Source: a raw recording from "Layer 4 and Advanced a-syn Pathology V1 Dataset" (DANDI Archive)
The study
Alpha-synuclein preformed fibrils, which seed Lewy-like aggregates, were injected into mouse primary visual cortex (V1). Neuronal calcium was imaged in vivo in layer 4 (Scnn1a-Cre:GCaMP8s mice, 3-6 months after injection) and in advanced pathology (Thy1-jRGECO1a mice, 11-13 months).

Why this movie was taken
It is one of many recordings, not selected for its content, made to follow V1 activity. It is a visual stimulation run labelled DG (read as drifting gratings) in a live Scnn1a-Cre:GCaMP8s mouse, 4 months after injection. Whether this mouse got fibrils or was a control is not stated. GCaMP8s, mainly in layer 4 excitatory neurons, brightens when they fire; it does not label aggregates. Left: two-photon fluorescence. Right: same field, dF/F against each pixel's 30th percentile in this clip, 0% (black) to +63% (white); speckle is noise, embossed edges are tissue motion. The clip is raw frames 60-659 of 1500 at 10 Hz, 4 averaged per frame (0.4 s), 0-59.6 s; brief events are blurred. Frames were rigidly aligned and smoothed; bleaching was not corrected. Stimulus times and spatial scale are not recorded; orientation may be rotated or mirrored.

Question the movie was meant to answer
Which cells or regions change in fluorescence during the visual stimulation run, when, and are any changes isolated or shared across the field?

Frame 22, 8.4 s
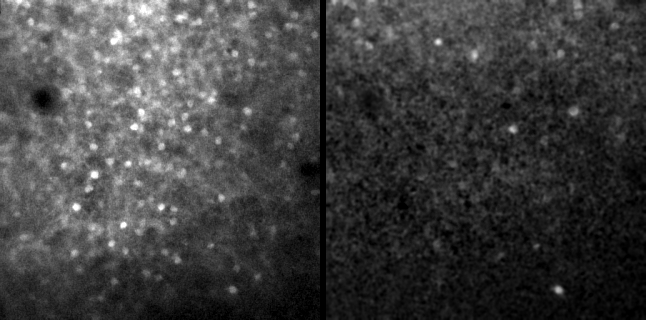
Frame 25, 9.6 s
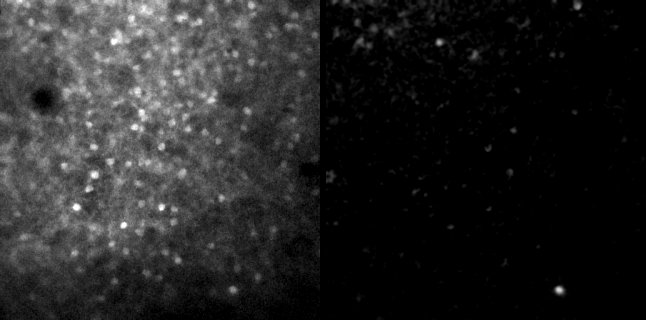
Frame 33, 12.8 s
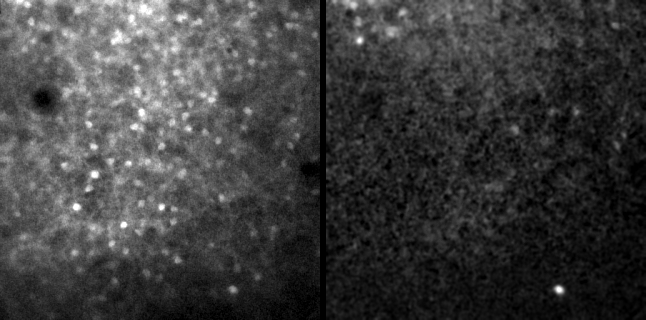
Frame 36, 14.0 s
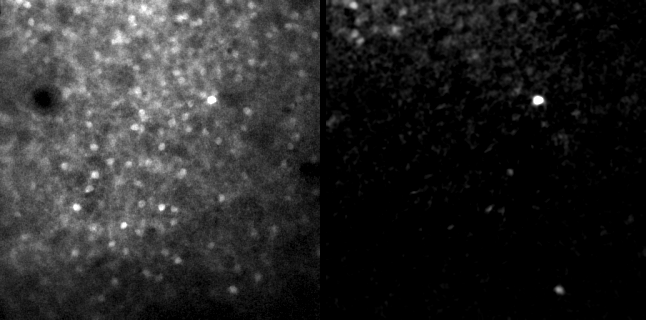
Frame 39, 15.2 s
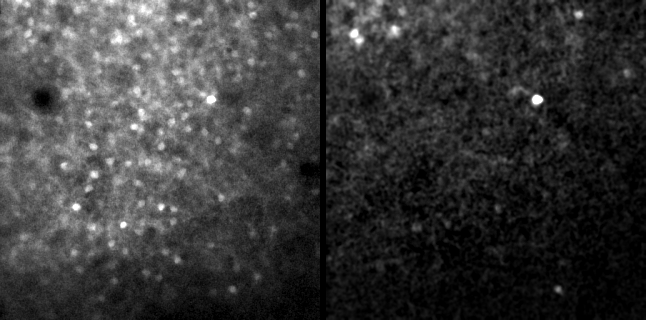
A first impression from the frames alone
Part of the early firing order seems to recur about 40 s later. Seen: two upper-field somata active around 4.8-10 s reappear at what look like the same positions at 44-50 s. The tight upper-left pair active at about 11.6-17 s then reappears at 55-59.6 s. An upper-edge soma is bright at 15.2 and 56.8 s, and a mid-field soma lit at 16.8 s matches one lit at 49.2 and 56.8 s. The notes treated these as separate events. Inference: a repeating grating block could replay tuned cells in order, as could a recurring spontaneous assembly. Against it: the strong mid-field soma of 13.6 s does not return comparably, and the far lower soma and the left soma of 16.8 s do not return on schedule. The matches were made by eye after the fact, and the clip holds barely 1.5 such cycles.

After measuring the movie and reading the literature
Same brain cells relight, but no proven sequence
Six visual-cortex cells picked out early in a one-minute recording do become active again roughly 40 seconds later, but most of the wider resemblance comes from one small patch of tissue, and whether the cells replay an order cannot be settled from so short a clip.

First, what could not be tested: the stimulus log, the other 90 s of the run and a spontaneous recording of the same cells were unavailable. The full-run test that the first reader proposed is therefore still open.

Layer 4 cells here fire in long, overlapping episodes. The reader's cell matches are right: 6 of 6 named somata, at the same positions, return well above noise. Only 4 of 6 have best lags of 40-45 s; the other two are nearer 48 s. Across the field, early activity does not predict late activity: 25 of 53 early cells were active late, against 11 of 19 others.

Is an order replayed? Similarity across 72 active cells peaks at 0.203 at 44 s. Shifting cells separately makes this look overwhelming, but that breaks shared slow states, a known hazard with autocorrelated signals. Against surrogates of matched slowness and dimensionality, p is 0.12, while inserted true repeats were easily detected. Order tests disagree: peak-time ranks are not preserved (rho 0.18, p 0.40), yet forward similarity exceeds reversed (p 0.04, uncorrected).

The effect is local. Removing 12 upper-left cells leaves 0.128 (p 0.33). The best neighbourhood, corrected for scanning, has p 0.033, but its neuropil alone carries much of the lag, 0.428 against 0.472 after full subtraction. A patch with two active spells is the simplest account, about 60% likely; its cause is untested. Motion and focus are poor explanations. Averaging four frames cannot create a 40 s lag, but cutting 60 s from a 150 s run could make two episodes look like a cycle.

Gratings remain a rival. A ripple near 4 s appears in cells in 5 of 5 grating runs and not in the one spontaneous run, though spectra are weaker evidence: highest near 4 s in 3 of 5. Ten such periods make 40 s, and that lag survives correction here only marginally (about 0.04); 0 of 4 other grating runs show it, while one has an uncorrected 11-period signal. No other movie of 5 has a significant band.

The nearest opened work shows recurring V1 layer 2/3 ensembles. What is left as new is one possible local 44 s recurrence in one mouse and one movie. Nothing can be said about fibrils, because injection groups are not recorded.

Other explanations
1. Repeating grating block replays tuned cells (about 22%). FOR: lag-profile ripple of 3.95-3.98 s in cells of 5 of 5 grating runs, 5.27 s in the 1 spontaneous run, plausibly a stimulus clock; 40 and 44 s are 10 and 11 periods; ten-bin lag r=0.11. AGAINST: ten-bin r -0.16, -0.11, -0.09, 0.00 in the other 4 grating runs (0 of 4, smallest p 0.126); though 1 of them (DG1004) has an 11-bin r=0.10, p=0.011 uncorrected, and order may be randomised or differ; UF1 stays active over at least two 4 s periods. The cell spectrum itself is highest near 4.0 s in only 3 of 5 grating runs, has a local peak in a fourth and is weak in DG1004; the spontaneous global signal also has a bump near 4 s. The clock is therefore inferred.
2. Recurring internally generated ordered assembly (about 12%). FOR: forward-over-reversed p=0.04; patch p=0.033. AGAINST: rank order p=0.40, all-cell p=0.12, and no repeat in 5 other movies.
3. Focus, motion, light or bleaching artefact (about 5%). AGAINST: stable registration, inactive cells 0.012 and regression leaves the band.
4. Shared neuropil or out-of-focus light: a contributor to any of the above, not a separate share. FOR: rings alone carry 0.428 in the patch. AGAINST: 0.472 remains after full subtraction, and somata are sharp.
5. Cells mismatched by eye (about 1%): excluded for the main six by checks.

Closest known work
Nearest opened: PMC8376248 (passages): ensembles in mouse V1 layer 2/3 recur in spontaneous and single-direction grating activity. Same: co-active cells returning. Differs: layer 2/3, 5 min sessions, weeks, no 40 s order. Left as new: at most one layer 4 patch with a possible 44 s lag in one movie.
PMC8643497 (opened, passages): striatal fibril seeding, layer 2/3 somatosensory cortex at 9 months, higher activity and synchrony. Same model class and method; no sequence analysis.
PMC7092962 (opened, passages): about 90% of layer 4 V1 cells respond to gratings; no recurrence test.
PMC11398661 (opened, passages): autocorrelation inflates false positives in naive shuffles; same statistical hazard.
PMC6971207 (abstract opening only): layer 4 V1, repeated phase-reversing gratings over days.
PMC8397766 (abstract opening only): stable V1 grating responses across sessions.
PMC12160389 (abstract opening only): stereotyped spontaneous dynamics, ferret before eye opening.

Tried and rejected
Independent-cell shift null (z about 8): anticonservative, also z 4-8 at long lags in other movies. Sharp 30.0 s peak in all 3 movies of mouse 1778: test artefact, since at half the clip the shift null has almost no variance. Named cells removed: 0.197 remains, so not merely hand-picked. Uncorrected patch p=0.005 replaced by the scan-corrected 0.033. Folding on the recording clock gave different response phases in DG1087 and DG1161 than in mouse 1778, so a stimulus clock starting with the recording was not established.

